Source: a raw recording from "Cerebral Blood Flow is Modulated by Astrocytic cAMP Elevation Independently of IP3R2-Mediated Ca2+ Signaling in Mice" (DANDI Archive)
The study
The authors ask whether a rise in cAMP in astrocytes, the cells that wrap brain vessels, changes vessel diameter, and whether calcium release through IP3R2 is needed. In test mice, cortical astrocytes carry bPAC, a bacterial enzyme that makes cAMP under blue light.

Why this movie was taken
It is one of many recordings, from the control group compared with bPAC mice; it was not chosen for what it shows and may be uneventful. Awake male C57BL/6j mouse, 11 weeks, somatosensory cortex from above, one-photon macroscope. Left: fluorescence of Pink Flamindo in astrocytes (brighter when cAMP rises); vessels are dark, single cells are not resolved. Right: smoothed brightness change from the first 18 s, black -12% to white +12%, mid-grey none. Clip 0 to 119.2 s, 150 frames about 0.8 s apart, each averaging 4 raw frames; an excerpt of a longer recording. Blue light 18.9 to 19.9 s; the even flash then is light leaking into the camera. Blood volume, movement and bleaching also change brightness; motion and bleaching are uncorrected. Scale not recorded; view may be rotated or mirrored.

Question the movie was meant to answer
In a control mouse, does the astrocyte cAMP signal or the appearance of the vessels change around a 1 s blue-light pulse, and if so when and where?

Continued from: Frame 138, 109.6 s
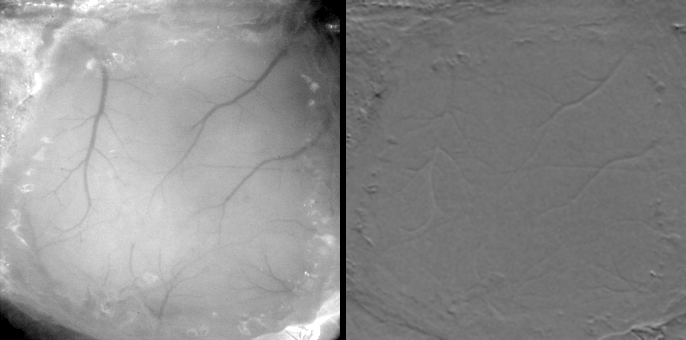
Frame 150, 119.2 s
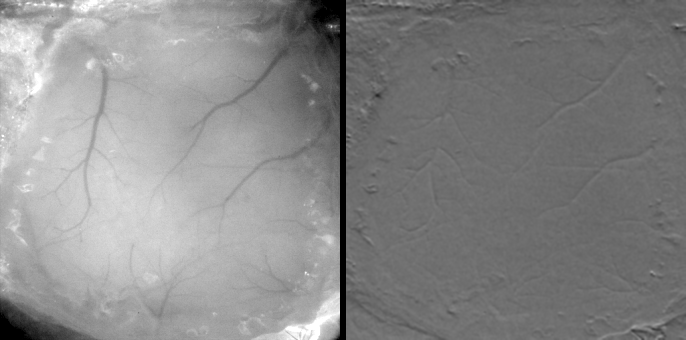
The pial vessels settle close to their pre-pulse state, and these control astrocytes show no new response. All three trunks stay within about 3% of their pre-pulse contrast, apart from a brief lightening of about 5% at 118.4 s, and the left and upper right trunks within 2% of their width, so mural-cell tone is near rest. The paired pale and dark edges on the right trunks and on the left tree's oblique branches persist because the brain has drifted slowly since about 30 s, mainly along the left trunk.

The Pink Flamindo signal sinks evenly by almost 1%, to about 2.1% below baseline at 117.6 s, and then recovers slightly as the vessels lighten. Bleaching and tissue blood could explain this; a slow fall in cAMP cannot be excluded, but no astrocyte region stands out.

Over the whole clip, the pulse produced no sustained or local cAMP signal here. The vessel swings within about 3 s of it resemble ones that came unprompted before and after, so spontaneous vascular activity, arousal and movement probably account for most fluctuations, though a brief response to the flash remains possible.

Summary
Astrocytes wrap the vessels that enter the cortex and set their cAMP by balancing adenylyl cyclases against phosphodiesterases; mural cells set vessel calibre. Pink Flamindo pools cAMP over many astrocytes, while blood absorbs light, so blood volume also alters the signal. In this control, the pial vessels fluctuated before the pulse: the trunks were lighter until about 4.8 s, and the left one overshot to darker at 6.4 s. The flash at 19.2 s was stray light. All three trunks lost 8–15% of their contrast at 20.8 s and recovered by 22.4 s, the left overshooting. Similar swings followed unprompted: lightening at 28–30, 47.2, 62–63, 83–88 and 94.4 s, with refilling of all three trees at 49.6, 64.0 and 89.6 s. The left trunk also narrowed by 4–6% at 30–35 and 95–100 s and then relaxed; the right trunks hardly changed width. The brain drifted slowly from about 30 s, which edged vessels without causing the swings. Pink Flamindo drifted to about 2% below baseline, with partial recoveries when the vessels lightened, probably through bleaching and blood volume.

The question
The movie answers largely, for one pulse. The astrocytes showed no sustained or local cAMP rise: an even excess at 20.8 s, about 2% above the level just before the pulse, was gone by 22.4 s. Three other awake control recordings given the same pulse, one from this mouse, had an even excess of about 0.7–2.2%, whereas a bPAC mouse still read about 16% up at 20.8 s and took over a minute to return. The control excess may be a light effect on the sensor, since other mApple-based sensors are photoactivated by blue light (PMC11095934), or less tissue blood; a very small cAMP rise cannot be excluded. The pulse itself (19.2 s, some at 20.0 s) is unreadable. Vessel appearance did change: the trunks lightened at 20.8 s and the left darkened by 22.4 s, with no more than about 3% change in the left trunk's width. The same sequence ran unprompted at 3–6 s and 47–50 s, which suggests spontaneous activity, but one pulse cannot rule out a brief response to the flash.

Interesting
1. The left trunk narrowed by 4–6% for about 5–6 s, peaking 2–3 s after the strong lightenings at 29.6 and 94.4 s. It may be an artery whose mural cells constrict, while the right trunks, which did not narrow so, may be veins. Confidence is moderate for the narrowing, low for vessel type. Two-photon diameters, flow direction and a smooth-muscle label would test this.

2. All three trunks lightened together within one or two frames, mostly without narrowing. A brief movement that pushes blood out of surface vessels would fit, because large draining veins lose haemoglobin at the start of locomotion in awake mice (PMC11931294). Arousal alone is an alternative. Confidence is moderate that less absorbing blood is involved, low for the trigger. Recording running, pupil and intracranial pressure, with haemoglobin imaging, would separate these.

3. Pink Flamindo rose as the vessels lightened and fell as they refilled (28–30, 47–50, 63–64, 88–90, 94.4 s), while its slow decline went its own way. Blood absorption explains the fast part better than noradrenaline-driven cAMP, because brief startle gave no detectable astrocyte cAMP change in other mice (PMC6981284). Confidence is moderate. A cAMP-insensitive red sensor and beta-adrenergic blockers would test it.

